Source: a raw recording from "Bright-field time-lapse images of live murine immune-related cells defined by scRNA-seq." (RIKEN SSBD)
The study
Single live mouse cells were filmed in bright field, then isolated by an automated cell picker and profiled by single-cell RNA sequencing, which gave each cell its type. One set covers three cell lines (T cell, leukemia, hematopoietic progenitor); the other covers primary blood CD4+ T, CD8+ T and B cells.

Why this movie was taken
It is one of many recordings in a collection pairing each cell's images with its sequenced type; it was not chosen for any event. It shows one cell of the T cell line, imaged in a mixture of the three lines (inferred from the file name). Greyscale transmitted light, Nikon Ti2-E, 20x objective, one focal plane; brightness is optical contrast and depends on focus, not a reporter. 30 frames, 1 min apart, 0 to 29 min. The field is a 32 x 32 µm crop, enlarged 4x (0.08 µm per pixel as shown; original 0.32 µm), with fixed contrast. The crop appears to be re-centred on the cell in each frame (inferred), so travel across the dish cannot be read. Any other cell in view is of unknown type. No treatment or control is recorded; medium, temperature and substrate are unknown.

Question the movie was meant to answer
What do the outline, size and internal texture of a single live cell of this line look like in bright field, and do they change over 29 min?

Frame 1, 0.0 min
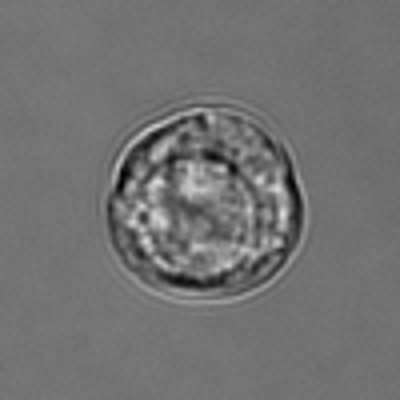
This is a single living cell of a mouse T cell line, a lymphoid cell that grows in suspension and divides continually. With little or no adhesion to spread it, such a cell is normally rounded by its contractile actomyosin cortex under the plasma membrane, while the nucleus takes up much of its volume. The cell is about 16 µm across, far larger than a resting blood T cell (roughly 6–8 µm in other work), as expected of a cycling line that is building mass.

The cell appears intact and in interphase. A smooth, refractile margin encloses it, with only slight flattening and shallow indentations, and there is no obvious bleb, uropod or cleavage furrow. Inside, a curved boundary about 9–10 µm wide probably marks the nuclear envelope; its mottled interior would be chromatin and perhaps nucleoli. The nucleus sits off-centre, leaving a thicker crescent of cytoplasm on one side, where granular texture probably reflects mitochondria, vesicles and lipid droplets, which unlabelled optics cannot tell apart.

The recording asks whether outline, size and texture hold steady or change over 29 minutes, before sequencing identifies the cell. One still frame cannot show whether its cortex or organelles are moving.

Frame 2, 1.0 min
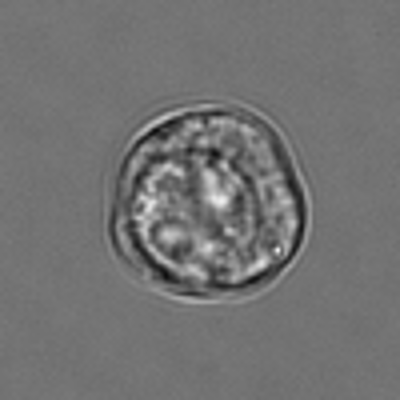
The cell is reshaping its surface without changing size: it stays about 16 µm across, while the notches at its top and flank smooth out and its upper shoulder becomes straighter. A one-minute adjustment fits local shifts in tension as cortical actin turns over and myosin pulls on it, which in other cells takes tens of seconds. No bleb or directed protrusion forms, so the cell is not visibly polarizing to migrate.

The nucleus keeps its off-centre position, with the thick cytoplasmic crescent still on the same side, which argues against a large in-plane rotation of the cell. The fine texture has changed far more than the outline. A rounded body now stands out within the nuclear outline, perhaps a nucleolus or a vesicle lying above or below the nucleus, and a compact refractile granule, possibly a lipid droplet, appears in the peripheral cytoplasm. Organelle movement would explain part of this, but a slight tilt of the cell or focus shift could bring the same structures into view.

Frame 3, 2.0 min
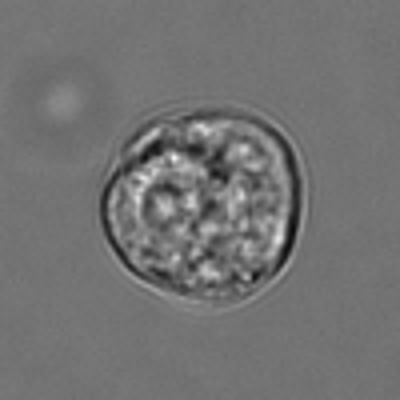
The cell has probably rolled, as a weakly attached lymphoid cell can when fluid or neighbours nudge it. The rounded body beside the nucleus's thin-cytoplasm side has moved about 2 µm along the cell's flank, and a small refractile granule that may be the one seen a minute ago lies about 30° further round the periphery. Both shifts run in the same rotational direction, which fits whole-cell rotation better than independent organelle transport, although neither identity is certain.

The nuclear boundary beside the thick cytoplasmic crescent can no longer be traced, and granular texture covers that region. An out-of-plane tilt or focus change could bring cytoplasm over the nucleus. Nuclear envelope breakdown could also erase the boundary, but one frame without visible condensed chromosomes does not support it.

The cortex remains flexible: one flank now bulges as a broad, smooth lobe beside a shallow new notch. Cell width stays about 16 µm, so there is no visible swelling or shrinkage.

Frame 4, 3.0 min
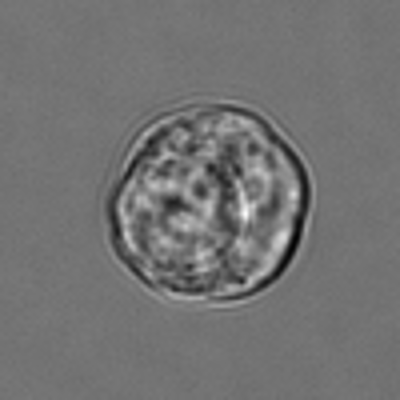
The cell has probably kept turning, bringing a different section of itself into the focal plane. A long curved boundary, about 10 µm from end to end, now separates a coarsely granular region from a narrower, smoother one. It could be the nuclear envelope seen again, with the nucleus on its concave, granular side and the cytoplasmic crescent beyond, though a cleft or fold in the nucleus would look similar. If it is the envelope, breakdown at 2 min becomes unlikely, and a tilt or focus change better explains the lost edge.

The large rounded body can no longer be identified; two smaller ring-like bodies, perhaps vesicles or nucleoli, lie on either side of the boundary. With so little to follow between frames, organelle transport cannot be separated from rotation.

The cortex has reshaped too: the upper notch has smoothed, the formerly round flank has a blunt corner beside a flattened shoulder, and a shallower corner marks the opposite side. Width stays near 16 µm, with no furrow or sustained protrusion.

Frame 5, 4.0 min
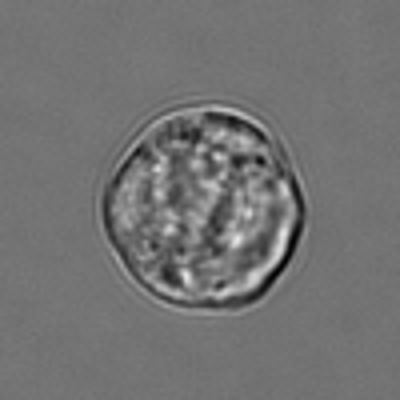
The cell's interior has rearranged again within a minute while its volume probably held steady, since the cell is still about 16 µm across. The long curved boundary has gone, leaving a shorter, broken band tilted the other way, and neither ring-like body can be matched to anything now. Small refractile granules, perhaps vesicles or lipid droplets, are scattered through most of the cell. Continued rolling, a focus change or fast organelle motion could each do this. Because the boundary lasted only one frame, my earlier use of it against nuclear envelope breakdown was too strong, although no condensed chromosomes or mitotic plate are visible.

The cortex keeps shifting its corners: one flank has rounded out where a shallow corner stood, while the opposite corner is sharper. On the flattened shoulder above that corner, a thin second contour lies outside the dark margin. This may be membrane slightly lifted from the cortex, as in a shallow bleb, or a sloping edge seen out of focus.

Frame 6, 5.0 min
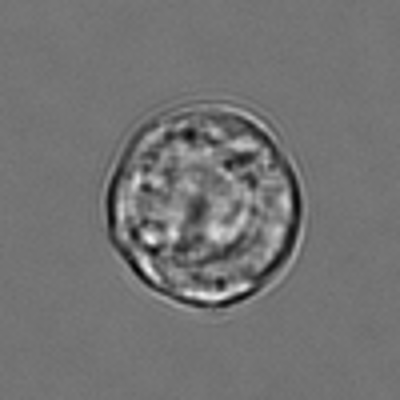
The cell has probably stayed in interphase with its nuclear envelope intact. A curved boundary again encloses a smoother central area about 8-9 µm across, while refractile granules lie mostly around it, as organelles in the cytoplasm surround a nucleus. This makes envelope breakdown less likely. A diffuse patch near its centre could be a nucleolus, although material above or below the nucleus could look the same.

Several granules seem to have kept their places: one near the lower margin, a cluster near the top and a group inside the upper flank. If these matches are right, the cell turned little in its plane during this minute, so a slight tilt, focus change or local organelle movement better explains the altered texture than the continued rolling I favoured.

The cortex has relaxed the sharp corner into a smooth arc, while the opposite lower flank has flattened below a new blunt corner. The second contour on the upper shoulder is no longer distinct, consistent with a bleb settling back or a changed edge angle. Overall size is nearly unchanged.

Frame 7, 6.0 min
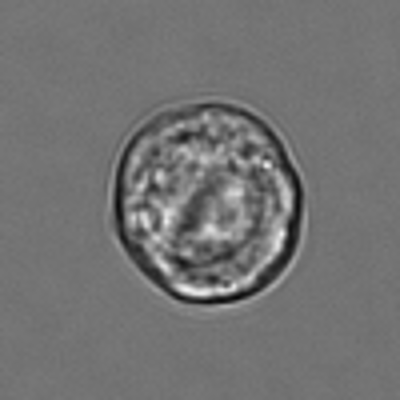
The nucleus has probably stayed in place for a second consecutive minute. The curved boundary persists on its lower side and can be followed up one flank, with a granular cytoplasmic crescent outside it. Dark granules remain near the lower margin and the top of the cell, so there was little in-plane rotation. The group inside the upper flank has broken into separate spots beside a new bright granule, which fits local organelle movement or a small focus change.

The diffuse central patch now appears as an oblique band about 5 µm long. A nuclear fold or an elongated nucleolus would explain it. A metaphase plate seen edge-on could look similar, but the apparent envelope around it argues against that.

The cortex has softened the lower corner, while the opposite flank has a shallow notch above a low bulge. The dark rim is thicker along both lower flanks, perhaps from organelle-poor peripheral cytoplasm or from a sloping edge out of focus. The cell is marginally narrower, too little to show volume loss.

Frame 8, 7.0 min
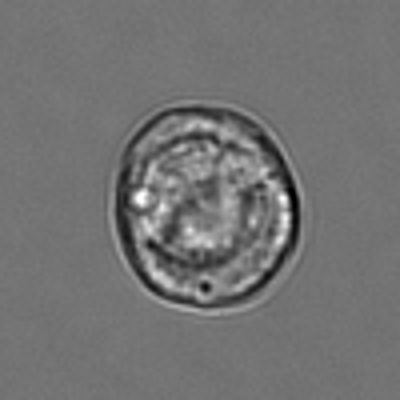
The nucleus is probably still intact, and more of its envelope now lies in focus. The lower boundary has persisted for a third frame, and a matching arc has appeared beneath the top of the cell, so together they outline a nucleus about 10 µm across. The upper arc breaks at a small notch with a faint line running inward, perhaps a nuclear fold or cleft. The oblique band has broken into irregular patches, which weakens the metaphase-plate alternative and better fits chromatin, nucleoli or folds in an interphase nucleus.

The cell has probably also turned in place: its internal pattern as a whole matches that of a minute ago best after a rotation of about 20°. The lower dark granule does not clearly share this turn, so its identity or the turn is uncertain. A strongly refractile body about 1.5 µm wide now stands out at one flank, and the cytoplasm above the nucleus looks smoother. The refractile bodies are probably lipid droplets or vesicles, brought into view by the turn, a tilt or a focus change as readily as by transport.

The cortex has smoothed the flank notch and lower corner, leaving a slightly taller oval with little change in size.

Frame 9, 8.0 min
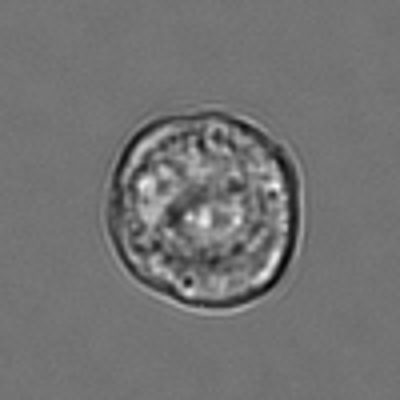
The cell has probably turned slightly in place. The compact dark granule near the lower margin has shifted about 1.4 µm along the periphery, and a more diffuse refractile patch lies slightly higher on the flank that held the strongly refractile body. If they are the same body, both moved the same way by roughly 10-15°. Independent organelle transport remains possible, especially as that body may simply have left focus.

The nucleus probably remains intact: its two continuous boundary arcs have broken into chains of dark spots along similar curves. These could be vesicles or mitochondria crowded around the envelope and brought into view by a small tilt or focus change. A ring-like body now lies near the top of the cell, perhaps a vesicle. The oblique central band is again partly traceable, so its breakup a minute ago was weak evidence against a metaphase plate; the surrounding boundary remains the better argument.

The cortex has made the cell rounder and slightly shorter, with a new notch beside the lower granule and shallow dents above, but no furrow.

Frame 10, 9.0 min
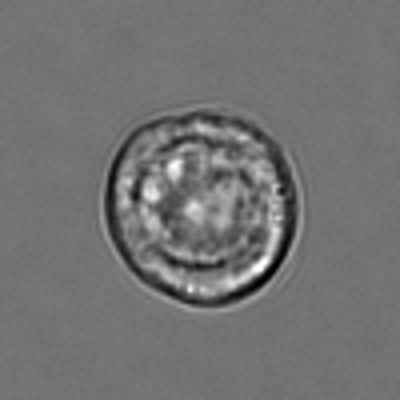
The nuclear envelope has very probably stayed intact: the chains of dark spots have given way to smooth, continuous arcs above and below the nucleus, about 10 µm apart, with a shorter segment along one flank. Envelope breakdown and reassembly would not fit into two minutes, so a small tilt or focus change best explains how the boundary came and went. The oblique central band is no longer traceable, leaving a bright central spot in mottled material. That fits nucleoli, chromatin or folds in an interphase nucleus, with no sign of a metaphase plate.

Two bright bodies inside the upper flank lie near similar patches seen a minute ago, so the slight turn I suggested at 8 min has probably not continued. The compact lower granule has gone from view, and its loss cannot be separated from a move out of focus.

The cortex has rounded out the notch beside that granule, leaving a smoother cell of nearly unchanged size, with no furrow or protrusion.

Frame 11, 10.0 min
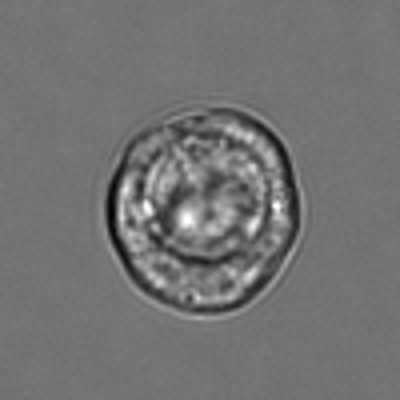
The nucleus is intact, and its envelope is now traceable around most of its circumference, enclosing a nearly round body about 10 µm across. Earlier frames showed only separate arcs, so this is the strongest evidence yet for interphase. The central bright spot is larger and brighter close to its former place and is probably a nucleolus, though material above or below the nucleus could look the same.

A small shift in focal level probably explains much of the new texture: a granule at the lower margin appears dark almost where a bright one lay, as a refractile body can when it crosses focus. The two bright bodies in the upper flank are gone from their places; an elongated one beside the envelope may be the lower of them, moved about 1 µm.

The cortex has flattened one lower flank beneath a blunt corner and slightly dented the opposite upper shoulder. The cell is marginally taller, with the thickest cytoplasm below the nucleus, but shows no furrow, clear bleb or swelling.

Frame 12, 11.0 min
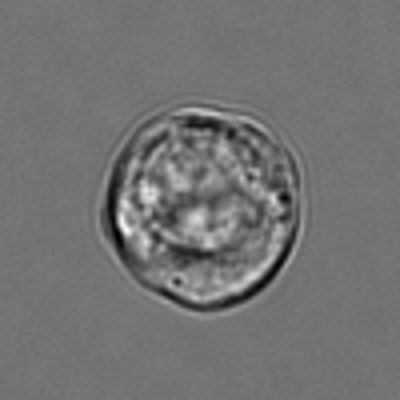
The cell has probably tilted slightly, so the focal plane now cuts a different part of the same interphase nucleus. The lower envelope arc and the upper arc on one flank persist, and the central spot, probably a nucleolus, stays within about 1 µm of its place but is dimmer. The envelope on the opposite flank is lost behind an oblique chain of granules. Two dark granules now lie at that flank's edge, while the cytoplasm below the nucleus looks smoother. Organelle transport could contribute, but changes on several sides at once favour tilt or a focus change. If the dark granule near the lower margin is the one seen a minute ago, it moved about 1.6 µm, partly inward, which in-plane rotation alone would not explain.

The cortex has rounded out the flattened lower flank and dented the opposite one. Above that dent, a thin contour bows beyond the dark margin, perhaps a shallow bleb or a sloping edge. Overall size is nearly unchanged, with no furrow.

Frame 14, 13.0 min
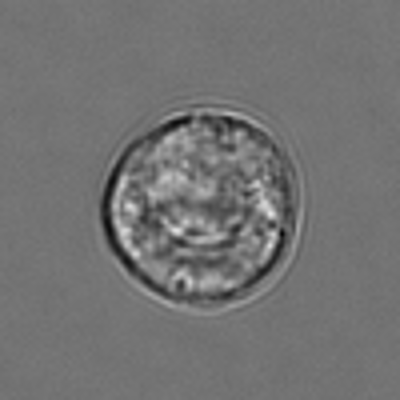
The cell has stayed in interphase while its cortex evened out its outline. The lower nuclear envelope arc has persisted throughout, though it now lies about 1 µm nearer the cell centre, with fainter parallel lines beside it. These could be folds, but are more likely out-of-focus fringes of one boundary. An oval, 5–6 µm across, appeared inside the nucleus at 12 min and had gone by 13 min, so it was probably a nucleolus or nuclear lobe crossing focus.

The dark granule near the lower margin vanished at 12 min and reappears within 0.5 µm of its place. If it is the same granule, it left focus rather than being transported, and the cell barely turned in its plane.

The corner and dents of 11 min smoothed mostly within the first minute, as relaxing cortical tension would allow. By 13 min a thin contour lies about 1 µm outside the dark margin on the flank opposite the earlier one. This may be a broad, shallow bleb, but a tilted, sloping edge fits as well. Overall size is nearly unchanged.

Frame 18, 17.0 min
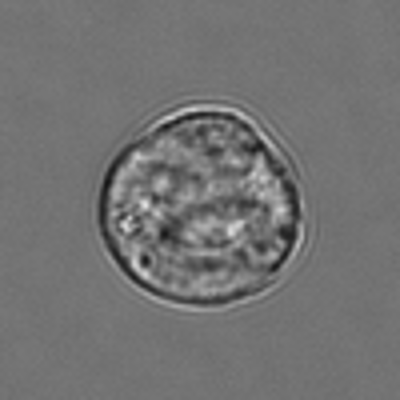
The cell kept an intact interphase nucleus against one side of its cortex. From 14 to 16 min the envelope could be followed almost all the way round, enclosing a nearly circular body about 10 µm across with no condensed chromosomes, stronger evidence than at 10 min. The parallel lines of 13 min gave way to one boundary, supporting out-of-focus fringes over folds. By 17 min only the lower arc remains clear, so tilt or focus has probably moved the section again.

The cell rocked in its plane, carrying organelles and nucleus together. From 13 to 14 min the dark lower granule, a refractile body on the adjoining flank and dark material on the opposite flank all turned about 8–14° in one direction. The pattern then held nearly still until 16 min and turned back about 15–25° by 17 min. Such shared turns favour whole-cell rotation over transport of single organelles. The lower granule ends about 3 µm from its start in the opposite sense to the later turn, so it may have slid locally or been confused with a neighbour at 15–16 min.

The cortex flattened the upper flank by 15 min and has kept it flat, longer-lived than most earlier dents. The thin contour of 13 min is gone, so any bleb settled back; cell size is nearly unchanged.

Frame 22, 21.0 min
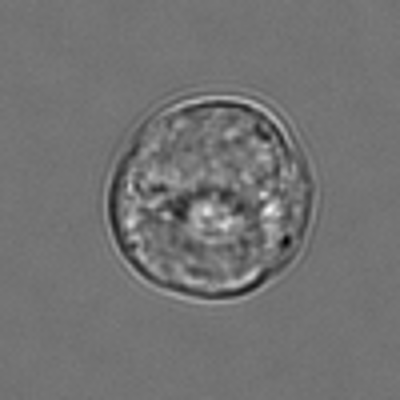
The cell has rocked in its plane: its contents apparently turned about 10–20° one way by 18 min, then 25–35° back by 20 min, and had nearly stopped by 21 min. A flank granule, a refractile body on the opposite side and dark spots at one end of the oblique band all fit this sequence, so whole-cell rolling explains it better than organelle transport. The granule looks dark, then bright, then dark again, suggesting small tilts or focus changes as well.

The nucleus's limits are less certain than I implied. At 20 min a boundary encloses a granular oval of about 5 × 7 µm, with a dome about 9–10 µm wide above it. An indented nucleus with organelles crowded into its fold could look like this; no condensed chromosomes or furrow are visible.

The cortex kept its flat shoulder through 19 min, so this flattening has outlasted the earlier dents by several minutes; from 20 min a rounded dome partly fills that side. By 21 min a crescent about 2 µm wide lies outside an inner margin on one flank; its granular contents argue against a fresh, organelle-free bleb. Size is nearly unchanged.

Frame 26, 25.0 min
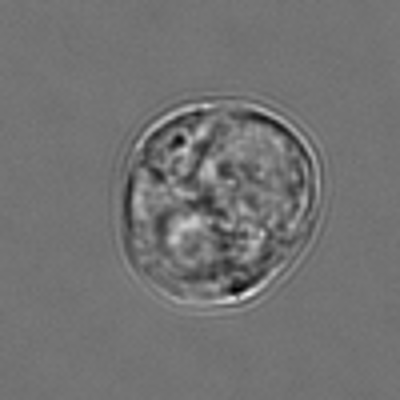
The cell has turned in place again, so the stop at 21 min was only a pause. If the dark granule on its flank is the same body throughout, it moved about 50° round to the lower margin, mainly in the first and last minutes. From 22 to 25 min a granule on the opposite side turned about 30° in the same direction, favouring whole-cell rotation over separate transport, though both identities are uncertain around 23–24 min.

By 24 min a smoother dome about 9–10 µm wide borders a granular wedge and a second compartment with a ring-like body 3–4 µm across; much of this persists at 25 min. An indented nucleus holding organelles in its cleft would explain it, with the ring probably a nucleolus or vesicle. Two nuclei or an overlapping cell remain possible.

The cortex has flattened the lower flank and keeps a shallow notch opposite, but no deep, paired furrow suggests cytokinesis. Size is nearly unchanged.

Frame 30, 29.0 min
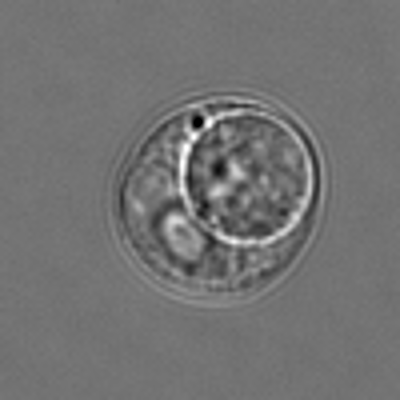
The cell's largest internal compartment, probably the nucleus, is sharply bounded again but has not visibly grown. Its edge is scalloped at 26 min; from 27 to 29 min it is an almost complete circle about 10.4 µm across, close to the nearly circular envelope of 14–16 min. The new feature is its contrast: a bright rim outside a dark inner edge, the reverse of 14–16 min and weakly present by 26 min. Nucleoplasm is normally less dense than cytoplasm (PMC12356907), so a diluted cytoplasm could reverse the edge, but so could the nucleus moving through focus.

Early lytic death is possible but weakly supported. In pyroptotic macrophages, nuclei round up as the membrane ruptures, after cell volume rises by up to 30–50% (PMC6294780). Here the cell does not clearly swell between 25 and 29 min, and its margin, though faint at 29 min, was as faint at 25 min. A large vacuole or an engulfed or overlapping cell is not excluded.

The ring-like body lies outside this compartment, so it is a vesicle or belongs to a separate compartment, perhaps as a nucleolus in another nuclear lobe.

From 27 min the compartment and ring-like body turn about 20° together, suggesting whole-cell rotation; the dark granule beside them goes further, perhaps sliding locally. The cortex fills out the upper flank and holds a slight oval, about 1.1 times longer than wide, with no furrow.

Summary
A cell of this suspension-growing T cell line keeps its rounded shape, probably through a contractile actin cortex around a large nucleus and organelle-filled cytoplasm. Throughout, the cortex made and smoothed shallow dents, corners and flat shoulders, mostly within minutes, as expected if cortical tension varies locally; one flattened flank lasted from 15 to about 19 min. An envelope-like boundary about 10 µm across came and went, most complete and nearly circular at 10 and 14–16 min. With no visible condensed chromosomes or deep furrow, interphase is likely. Granules changed continually. Several landmarks turned together at 13–14, 16–19, 21–25 and 27–29 min, so the whole cell probably rocked and rotated, while tilt, focus and organelle motion also contributed.

From 27 to 29 min the largest compartment, probably the nucleus, stood out as a sharp circle about 10.4 µm wide. This is about its size at 14–16 min, but its edge contrast had reversed. The nucleus moving through focus or a change in cytoplasmic density could explain that. Early lytic death is possible but weakly supported: the cell did not clearly swell over the last minutes, and its margin was as faint at 25 min as at 29 min.

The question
The movie answers this partly. The outline is round to slightly oval, with changing shallow dents and corners (0, 4 and 8 min), and is about 1.1 times longer than wide from 25 min. Size is the clearest answer: the cell stays about 16–17 µm across, its outer diameter rising by only 2–4%, mostly by 18 min, which focus or tilt could produce. Texture changes most, from coarse granules and a boundary that comes and goes (0–26 min) to a sharply bounded compartment (27–29 min). This margin lacks the strong bright halo of three other recordings of the same line from the start, so focus or this cell's optical density differs from theirs. One focal plane cannot separate organelle movement from tilt or focus, and one cell cannot show what is typical of the line or distinguish it from the others.

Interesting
1. The probable nucleus reappears at 27 min at its earlier size but with reversed edge contrast. Living nuclei are usually less dense than cytoplasm (PMC12356907), so dilution of the cytoplasm is one explanation and a focus shift another. Confidence is high for the reversal, low for its cause and for death. Focal stacks with a DNA dye and a membrane-impermeant dye would test it. This cell's mitochondrial read fraction and RNA yield might also show stress.

2. A ring-like body 3–4 µm wide lies outside the round compartment late in the movie. It could be a vacuole, an engulfed fragment or a nucleolus in a separate nuclear lobe; confidence is high that it exists, low for its identity. DNA, lysosome and membrane dyes would separate these.

3. The cell's contents apparently rock and turn, by roughly 50° if the 21–25 min granule match is right. Fluid motion, weak attachment or cortical forces could drive this; confidence is moderate for rotation, low for cause. Tracking surface beads and labelled organelles in three dimensions, with and without actomyosin inhibitors, would help distinguish these.

